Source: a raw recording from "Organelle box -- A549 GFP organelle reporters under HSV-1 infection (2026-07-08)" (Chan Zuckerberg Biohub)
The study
Live human A549 lung adenocarcinoma cells, each well carrying one GFP-tagged organelle marker, were left uninfected or infected with mCherry-tagged herpes simplex virus 1 (HSV-1) at MOI 3 and imaged every 3 h on a spinning-disk confocal.

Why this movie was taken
It is one uninfected control field (well D5), one of 14 control fields with this marker (wells A5, D5), beside 21 infected fields (wells B5, C5). Nobody chose it for what it shows. Four panels show one field: top left, GFP-tagged ATP1B3, a plasma membrane marker, as a maximum projection that may not span the cells' whole depth; top right, label-free phase, one plane; bottom left, the viral mCherry channel, one plane (no virus was added here); bottom right, Hoechst (DNA), one plane. Seven frames, at 0, 3, 6, 9, 12, 15 and 18 h after virus was added to the infected wells; 0.351 µm per pixel. Cells can move, divide or detach unseen between frames. Fluorescence is shown with gamma 0.7 and fixed contrast; the brightest parts can saturate. Bleaching, drift and focus are uncorrected. Fields of one well may overlap and are not independent replicates.

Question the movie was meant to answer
Over 18 h without virus, what, if anything, changes in the cells, their nuclei and the ATP1B3 signal, as a baseline for infected wells?

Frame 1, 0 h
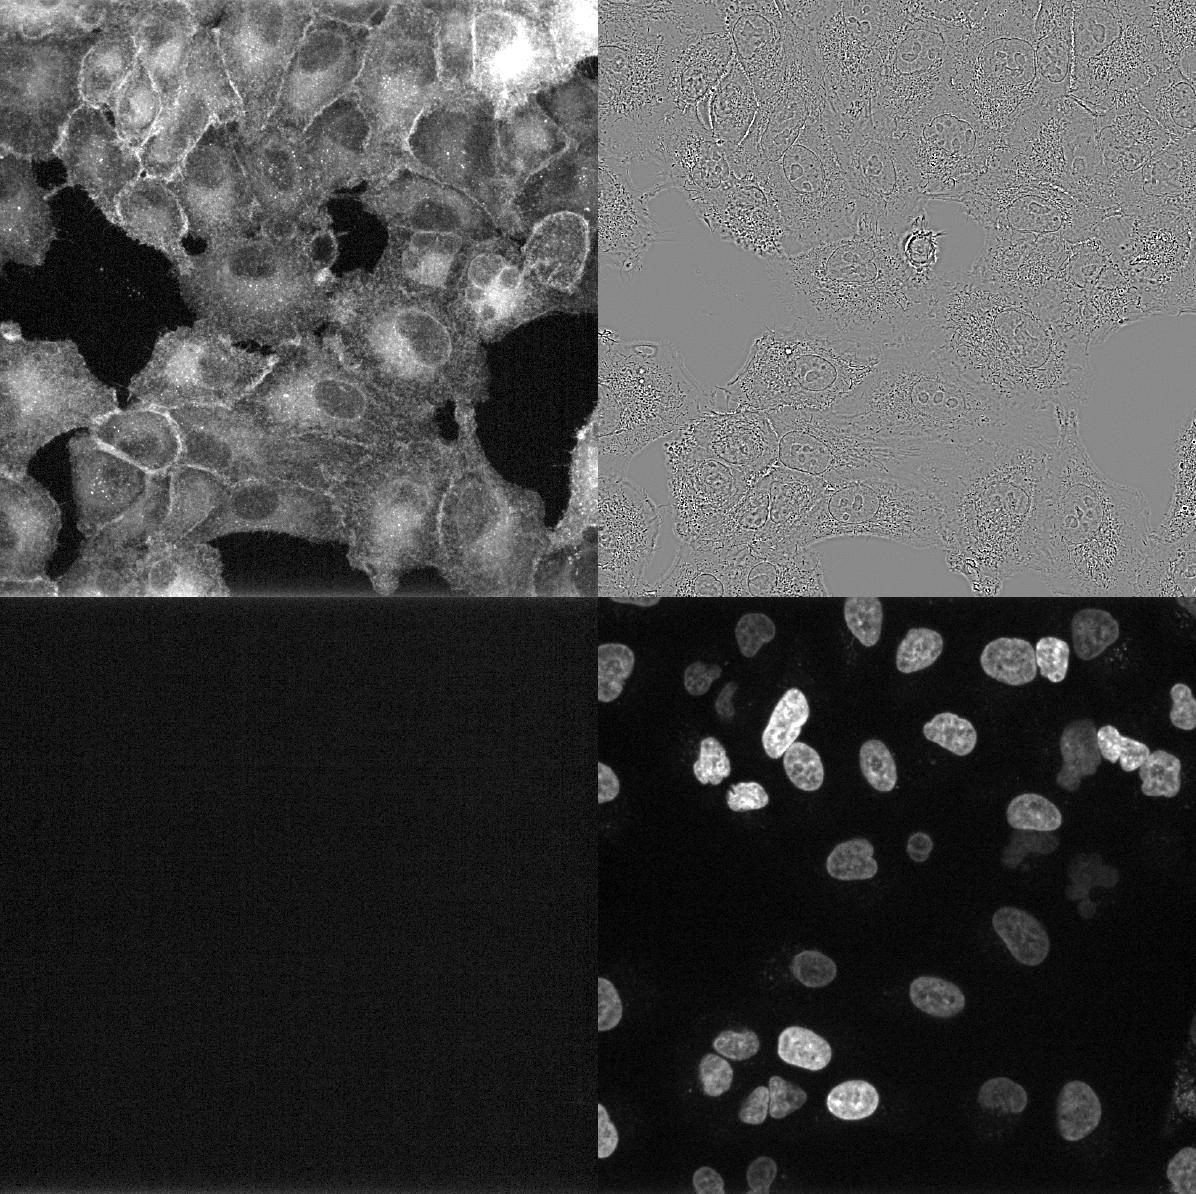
These A549 cells form a flat, not quite confluent epithelial sheet, and each depends on the Na⁺/K⁺-ATPase to pump sodium out and potassium in, holding its volume and membrane potential. ATP1B3 is a β subunit of that pump. From other work, β subunits assemble with the catalytic α subunit in the ER, and only assembled pairs leave for the Golgi and surface [PMC8192048]. The GFP tag can therefore report the secretory and endocytic pools as well as the plasma membrane.

All of these pools seem to be present now. ATP1B3 lines many cell-cell borders, where two membranes meet and stand upright, and covers the spread surfaces more faintly. It also fills a zone beside many nuclei, probably ER and Golgi, rims some nuclei as expected of ER-continuous envelope, and marks scattered puncta that may be endosomes or carriers. Expression differs between cells.

Most cells are well spread, with ruffled free edges facing the gaps and smooth oval nuclei containing clear nucleoli. Others are already unusual. Some nuclei are lobed or dim; a granular cell at the lower right edge holds many Hoechst puncta in its cytoplasm; and one small, round, phase-dense cell has a tiny two-lobed nucleus, so it may be dying or just poorly spread. The mCherry channel shows no cellular signal, as expected without virus. Later frames will show how much growth, movement and death occur without HSV-1.

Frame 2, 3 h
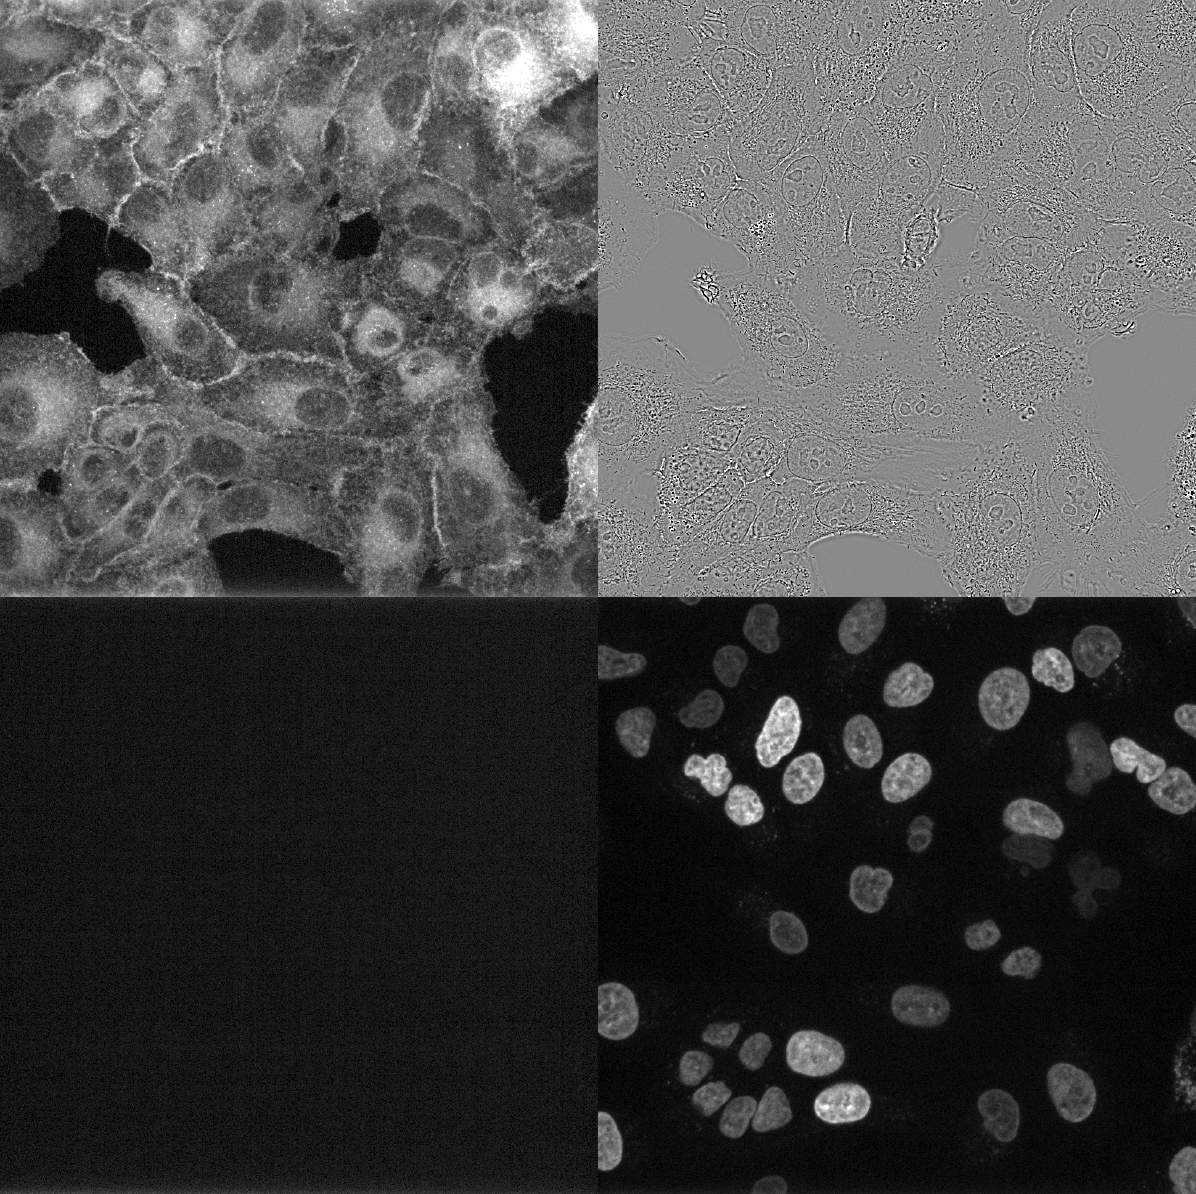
Without virus, these cells keep dividing and remodelling the sheet. One large nucleus in the central sheet has been replaced by two small, similar nuclei in compact, neighbouring cells, so that cell very probably completed mitosis unseen between frames. In the crowded group at the lower left, two nuclei appear to have become four, suggesting two more divisions. Each new central cell has ATP1B3 concentrated around its nucleus, probably because it has not fully respread and its secretory membranes remain packed into a thick cell body.

Nearby, a cell has stretched into the left-hand gap with its nucleus following, probably by actin-driven protrusion. ATP1B3 now lines its contacts with the cells beside and behind it, so pump-bearing borders reorganise as neighbours shift. The gap around the small, phase-dense cell has also narrowed; that cell persists with a two-part nucleus, which fits fragmentation but does not prove death. Dim, lobed nuclei also persist, so irregular nuclear shape alone would not indicate infection. The mCherry channel remains empty.

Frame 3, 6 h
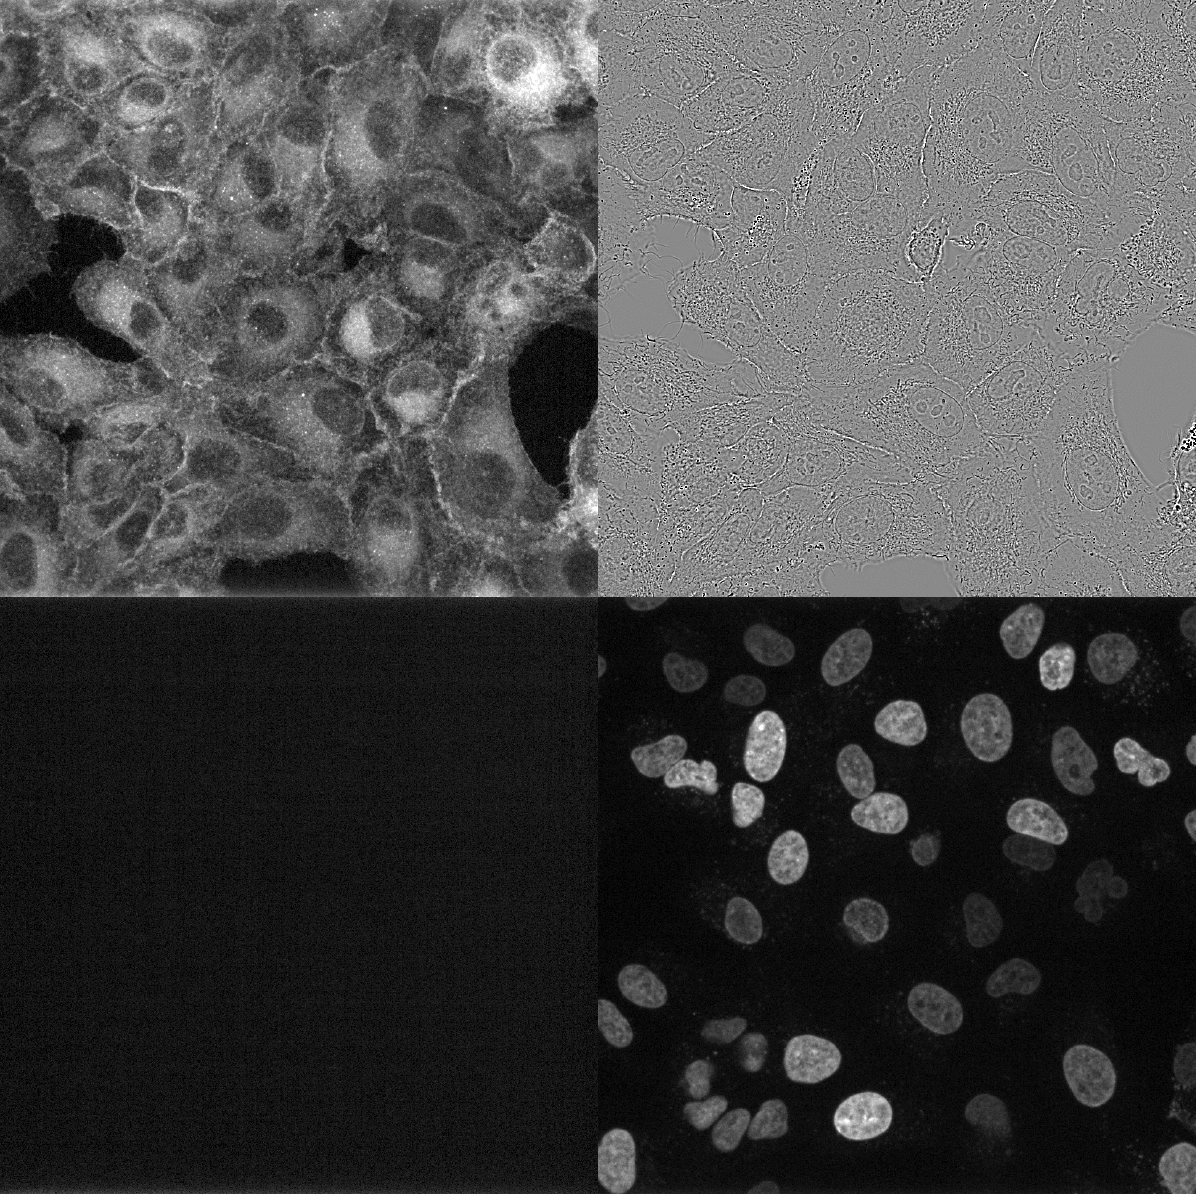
The central daughter cells are leaving mitosis behind and re-entering the sheet. Their nuclei have smoothed and roughly doubled in area, from about 110 to 210 µm², while Hoechst has dimmed, which fits chromatin decondensing and spreading through a larger, flatter nucleus. As the cells flatten, the ATP1B3 packed around each nucleus has become a crescent on one side, probably a rebuilt Golgi and nearby secretory membranes, so this strong perinuclear signal is normal here. The four newly divided nuclei at lower left have not enlarged similarly, perhaps because those cells are crowded.

Another cell has probably divided at the left edge, where one large nucleus at 3 h has been replaced by two smaller ones on either side of its old position, in adjoining cells. The edge cuts one of them, so entry from outside the field is possible. Meanwhile the gaps have shrunk from about 10% to 6% of the field, mostly by spreading and migration. The cell entering the left-hand gap has shortened: its nucleus has caught up with its front, and its ATP1B3-rich pool lies ahead of the nucleus, as in many migrating cells.

The small, phase-dense cell persists, but its nucleus now appears single and round, which weakens the fragmentation reading. The dim, lobed nucleus also persists, and mCherry stays empty.

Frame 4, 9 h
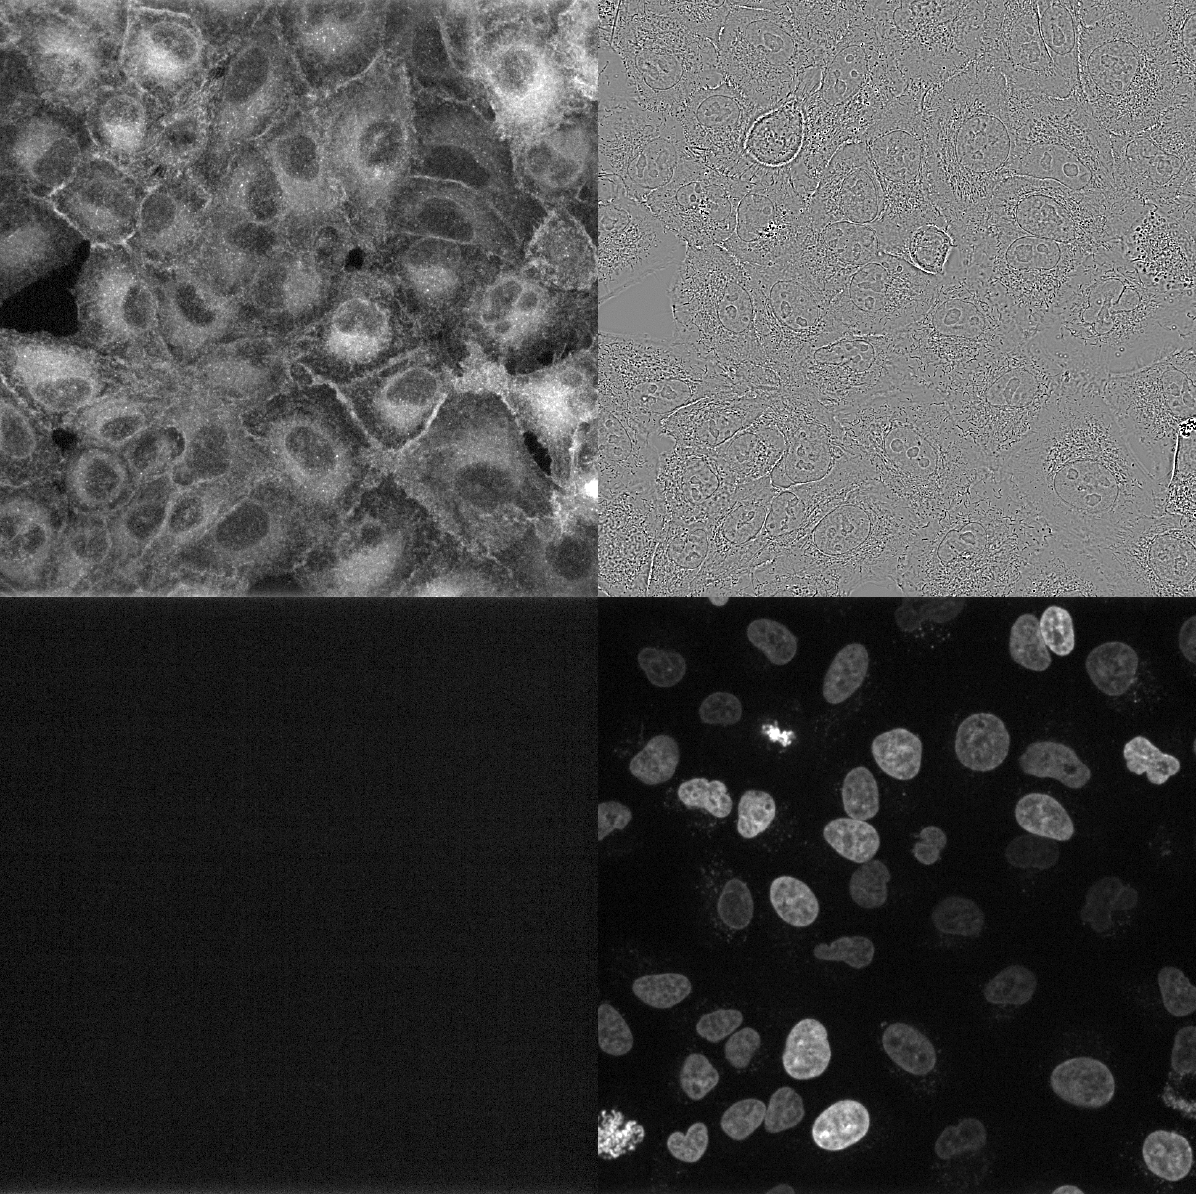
Two cells are now in mitosis, the first division caught directly rather than inferred. One cell in the upper left has rounded up, and its large, Hoechst-bright nucleus has become a compact, ragged chromosome mass, probably prometaphase or metaphase. The one at the lower left edge has coarse, separate chromatin clumps, fitting late prophase or prometaphase. The bright, large nucleus at 6 h was probably replicated DNA in G2. Uninfected cells therefore also round up and condense chromatin, which alone would not indicate HSV-1.

The sheet has nearly closed its right-hand gap: the large cell there has spread, and an ATP1B3-rich neighbour has moved in from the edge. ATP1B3 now lines their new contacts. The left and lower gaps have shrunk too.

The crowded lower-left nuclei have now enlarged and smoothed, so crowding at most delayed their recovery. The small, phase-dense cell's nucleus looks two-part again, so its fate stays unresolved. mCherry remains empty.

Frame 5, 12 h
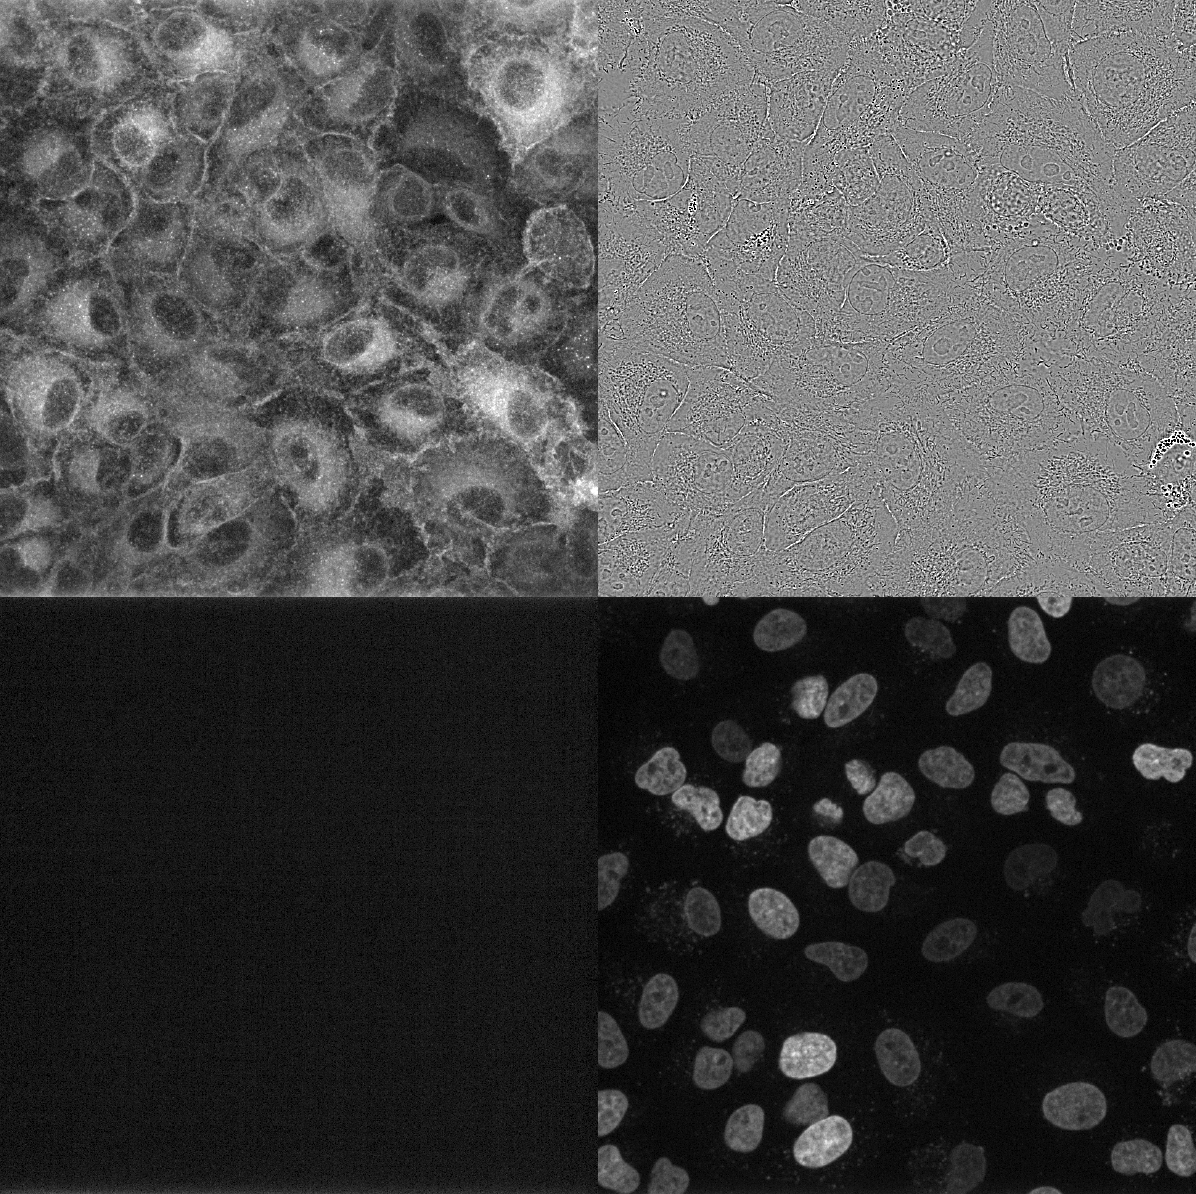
Both cells caught in mitosis at 9 h have probably finished dividing. No condensed chromosomes remain, and a pair of interphase nuclei lies near each former site. In the upper centre-right, a well-spread cell seems to have rounded, divided and begun respreading unseen: its single nucleus has given way to two small ones in compact, granular cells. ATP1B3 outlines both daughters but is not strongly packed beside their nuclei, so the bright perinuclear pool seen after division at 3 h is not universal, perhaps because expression differs. In the lower right corner, another large nucleus has given way to two smaller ones whose combined Hoechst matches the one they replaced, so that cell has probably divided too. Another small pair in the centre suggests a further division, with an uncertain parent.

The left gap has closed and the other openings have nearly gone, as spreading and migrating cells make the sheet almost continuous, with ATP1B3 along newly formed contacts.

The small, phase-dense cell has flattened and extended, and its nucleus, though still lobed, is larger than at 0 h, so it looks more like a slowly spreading cell than a dying one. The dim, lobed nucleus persists and mCherry stays empty.

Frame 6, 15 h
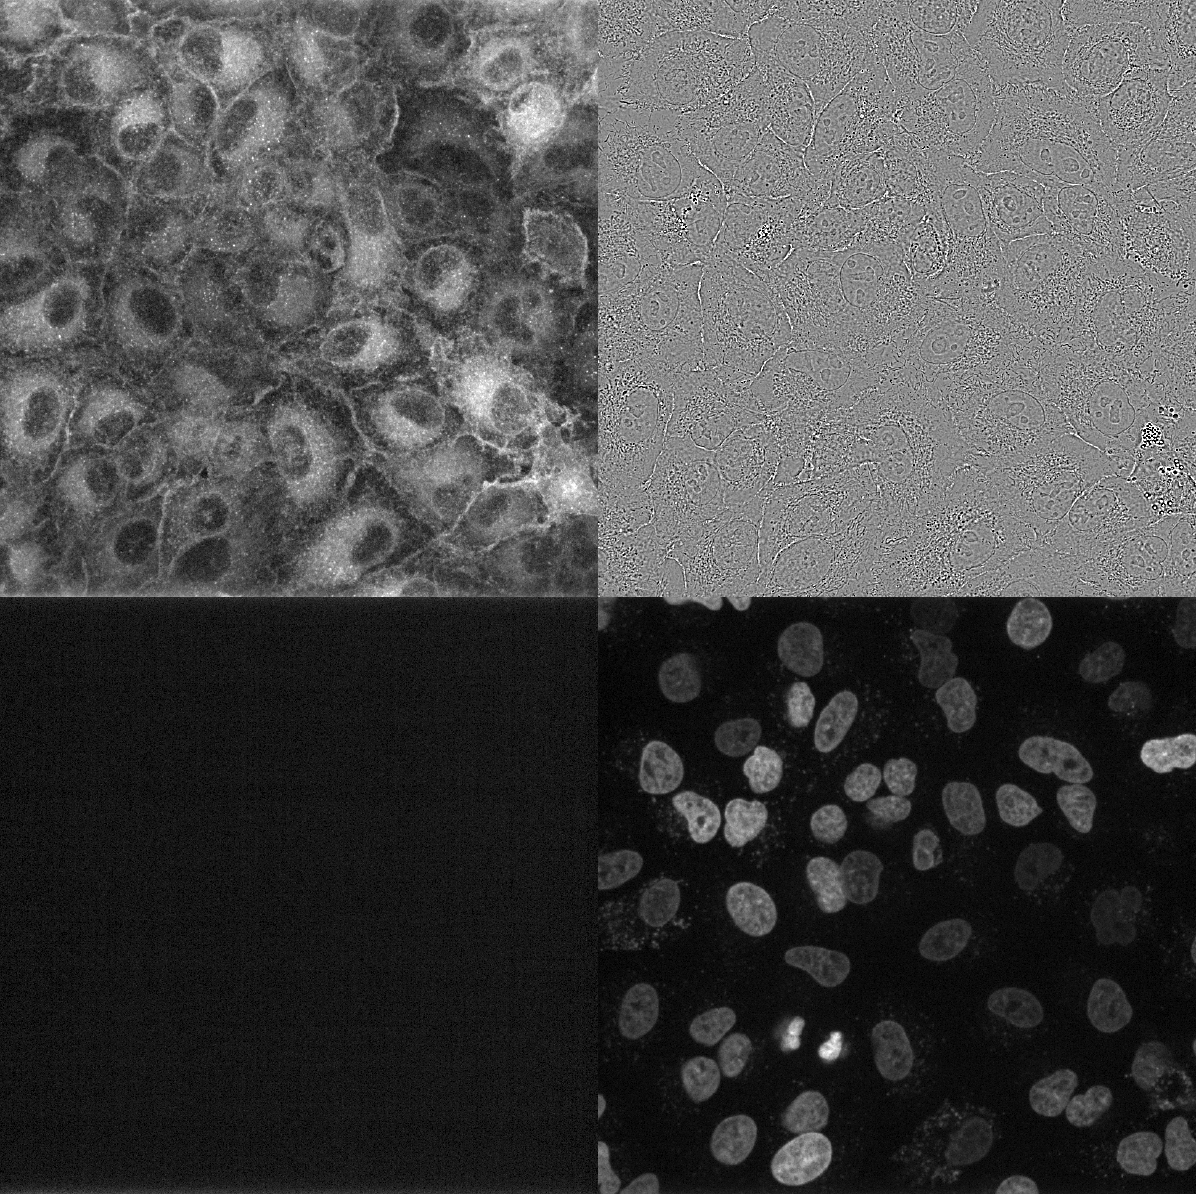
Division is again the main activity, and one cell is caught separating its chromosomes. The large, Hoechst-bright nucleus left of lower centre has become two compact bright masses, fitting late anaphase or telophase, so it was probably in G2 at 12 h.

Three other single nuclei have each given way to smaller pairs, suggesting unseen divisions: in the central cluster, the ATP1B3-rich cell at upper right and the broad cell at lower right. ATP1B3 marks a border between the lower-right daughters, so the pump lines newly formed contacts within 3 h. Both upper-right daughters carry strong signal, but the more compact one is brighter, perhaps because its membranes are stacked in a thicker body.

The upper centre-right daughters from 12 h have flattened, with larger nuclei. Near the bottom edge, an ATP1B3-rich cell has spread farther into the sheet, over ground that thin, faintly labelled cell margins already covered at 12 h. No cell-free gap remains. The small, phase-dense cell has narrowed again around a two-lobed nucleus, but that nucleus is neither condensed nor breaking up, so changing shape alone does not show death. mCherry remains empty.

